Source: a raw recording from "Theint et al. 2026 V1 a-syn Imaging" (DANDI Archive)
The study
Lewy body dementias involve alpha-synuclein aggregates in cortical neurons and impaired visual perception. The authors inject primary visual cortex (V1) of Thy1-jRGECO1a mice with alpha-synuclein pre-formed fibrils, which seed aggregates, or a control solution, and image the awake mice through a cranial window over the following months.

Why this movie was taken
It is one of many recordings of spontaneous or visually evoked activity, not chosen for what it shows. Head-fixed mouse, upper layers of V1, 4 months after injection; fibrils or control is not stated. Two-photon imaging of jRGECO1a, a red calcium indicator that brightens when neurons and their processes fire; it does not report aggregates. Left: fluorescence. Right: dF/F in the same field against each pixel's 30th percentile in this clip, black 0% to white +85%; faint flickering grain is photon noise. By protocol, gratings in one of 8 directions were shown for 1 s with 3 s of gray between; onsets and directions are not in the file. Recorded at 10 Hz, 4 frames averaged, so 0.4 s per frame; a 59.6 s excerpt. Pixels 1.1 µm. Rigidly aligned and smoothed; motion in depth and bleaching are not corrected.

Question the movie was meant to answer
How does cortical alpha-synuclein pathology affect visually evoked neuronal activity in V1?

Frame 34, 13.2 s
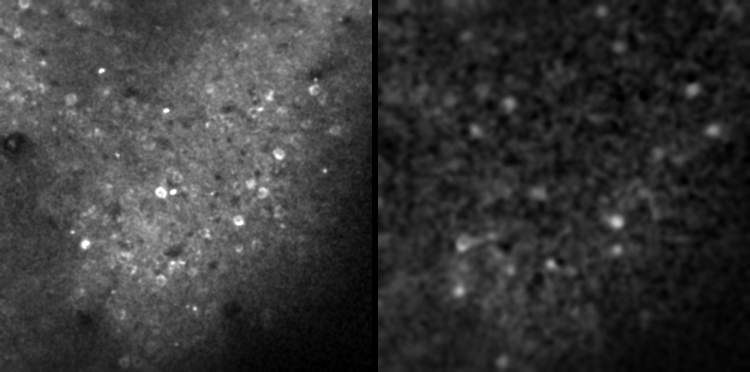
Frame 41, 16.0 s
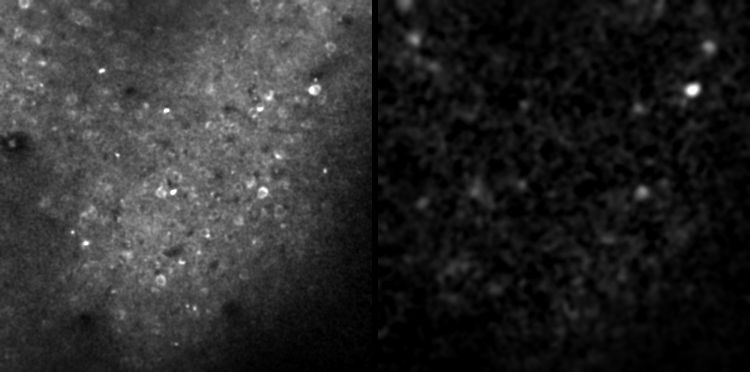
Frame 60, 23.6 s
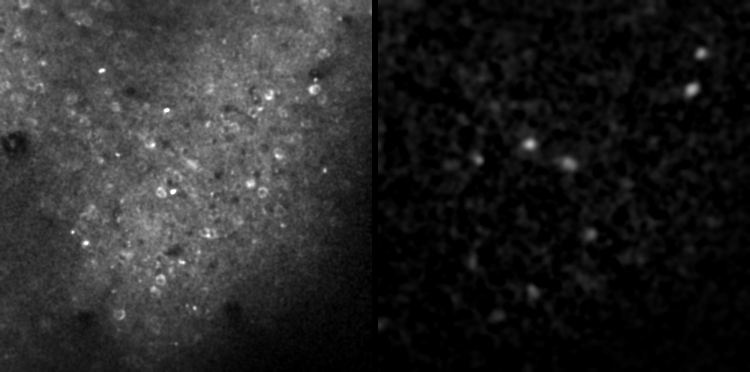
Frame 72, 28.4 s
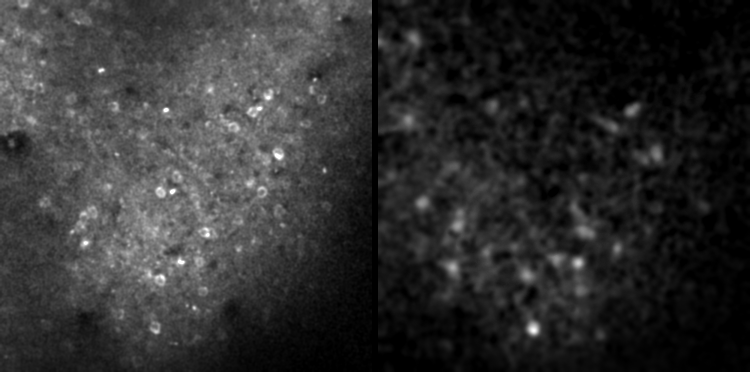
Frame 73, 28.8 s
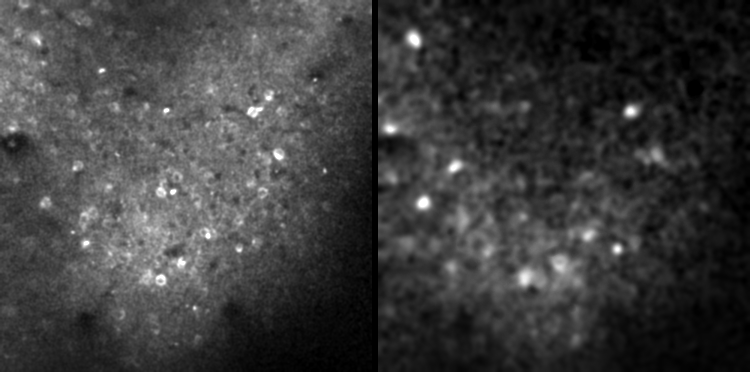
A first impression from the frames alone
Responses may recur after 32 s, eight stimulus cycles, as if a fixed sequence of 8 directions were repeating. Seen: the central ring is raised at 13.2 and 25.2 s, again at 45.2-45.6 s (modestly) and at 57.2-57.6 s (strongly), so both early events have a partner about 32 s later. The lower-left soma shows a faint disc at 57.6 s, 32 s after 25.2 s, and possibly a very faint ring at 45.2 s, 32 s after 13.2 s. The far-right soma and the ring beside the right-of-centre cell also pair up (5.6 with 37.2-37.6 s; 17.2 with 49.2 s). Inference: with 8 directions at 4 s each, a fixed order repeats every 32 s and would expose tuning hidden in a file without stimulus labels. Against it: the lower-left soma's event at 53.6 s has no noted partner near 21.6 s, the central ring is weakly raised at 10.0 and 16.8 s, movement touches 13.2 s, and fewer than two full repeats fit in the clip.

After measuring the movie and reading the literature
Neurons' response patterns repeat every 32 seconds
In this recording and one from a second mouse (2 of 5 grating movies by the cell-based test), the pattern of responding visual-cortex cells comes back after 32 seconds, as expected if eight grating directions were shown in one repeating order, though no stimulus log was available to check this.

The decisive test, comparison with a stimulus log, could not be run: the file has none. What follows is inferred from the responses.

Neurons in primary visual cortex prefer particular grating directions. If eight directions come in the same order, one every 4 s, each cell should respond at the same place in every 32 s round. The first reader suspected this from a few cells.

Those cells partly bear it out. The central ring brightens at 13.2 and 25.2 s and again at 45.2-45.6 and 57.2 s, but its 20 s event does not return. The lower-left soma's 53.6 s event, thought unpaired, has a partner at 21.2-21.6 s. The right-hand ring repeats five events. Eight cycles was the best lag in two of six spots measured, and the worst in an inert bright spot.

The population is the better test. Activity follows a 4.0 s rhythm, and the pattern across 183 spots is most similar to itself 80 frames later, 32.0 s. After removing the common response and slow state, eight cycles beats eleven other lags (z 3.7, corrected p 0.0004), at all ten cycle starts and for all six pairs of cycles. It survives without the named cells. Against it, a ROI-free version gives a weaker effect (z 2.2-2.4) and ranks three cycles higher at all four scales.

Other movies agree only in part. By the cell-based test, two of five grating movies show it clearly: this one and one from a second mouse. A third mouse shows it only in the ROI-free test. The two later movies of this same mouse give nothing dependable. The one spontaneous movie shows neither rhythm nor recurrence. Weak artificial tuning went undetected, so negative movies do not exclude a fixed order.

The best explanation is a fixed list of eight directions in this recording. Reshuffling cycles within blocks of eight did not reproduce the effect. In-plane motion was about a tenth of a pixel with no eight-cycle component. Frame averaging, alignment and smoothing act over at most 0.4 s and could not create a 32 s repeat; the short excerpt, with 14 whole cycles, is the main weakness.

The biology is ordinary direction tuning. The practical value is that such a recording could be folded at 32 s, with direction labels still unknown. Nothing bears on alpha-synuclein; treatment is not stated. The source paper could not be opened and may state the order. A repeated grating sequence is already published (PMC8397766), as is random order (PMC6448874). Reuse of one order across months, which mice might learn, has little support.

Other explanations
1) Directions reshuffled in every block of eight, with chance matches. For: such designs are published (PMC6448874), and 3 of 5 grating movies lack a clear cell-level effect. Against: within-block reordering reached the observed z in none of 1000 at each of 8 offsets in the main movie, and in at most 0.2% in mouse 122. That test shows the observed order is special; it does not show the order was intended. Likelihood 0.07. 
2) Slow arousal, running or vascular rhythm near 32 s. For: awake mouse; lag-1 similarity before detrending; running and pupil not recorded here. Against: population mean removed, narrow peak at 80 frames, lags 7 and 9 not raised. Likelihood 0.02. 
3) Motion. For: depth motion is uncorrected. Against: in-plane shifts of 0.1 px without a lag-8 peak; inert spot shows no recurrence. Likelihood 0.01. 
4) Chance or eye-picked pairs. For: under two repeats, unpaired events exist. Against: lag-corrected p 0.0004, persists without named cells, repeats in a second mouse. Likelihood 0.02. 
5) Processing: averaging 4 raw frames, rigid alignment, smoothing and rescaling act within a frame or over 0.4 s, so they cannot create an 80-frame recurrence. The percentile baseline is one value per pixel; the grid test did not use it. Subtracting the cycle mean lowers all lags at multiples of 10 equally and is matched by the permutation null. Excerpting limits the test to 14 whole cycles and could exaggerate or hide it.

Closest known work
PMC8397766 (opened, passages), the nearest: awake mouse V1, two-photon, 8 repeats of a 12-orientation grating sequence, stable tuning. Same: cells re-driven on each pass of a repeated sequence. Differs: order known, GCaMP6s, no alpha-synuclein. Left as new: only that a repeat of 32 s can be recovered from unlabelled frames of this dataset; no new biology. 
PMC6448874 (opened, passages): eight directions in random order within each repetition, unique per experiment; the opposite protocol and the main rival. 
PMC6181368 (opened, passages): Thy1-jRGECO1a mice, eight-direction gratings, tuned V1 cells, anaesthetised; order not stated in passages read. 
PMC8643497 (opened, passages): in vivo cortical circuit dysfunction after alpha-synuclein seeding; passages read contain no grating experiment. 
PMC10849505 (search abstract only, not opened): multi-day sequence learning in mouse V1; relevant only if mice learn the order.

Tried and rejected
Aligning inferred similarity maps across movies: 1 of 15 comparisons stood out, not convincing. Registering the 4-month field to later ones failed; 6 and 7 months matched, but the cell-by-cell sequence comparison was null. A frame-lag ranking after subtracting the cycle mean was discarded: lag 80 ranked 76 of 101 there, because the subtraction pushes every multiple of 10 frames negative; a check and the permutation tests are used instead. The first, non-detrended cycle-mean test gave lag 8 z 2.9 in the main movie (1.4-2.9 over 10 cycle starts, p 0.004-0.09) and -1.1 to 1.1 in the other grating movies. Half-cycle windows lose the effect at 5 of 10 offsets (4 to 8), probably those off the response.

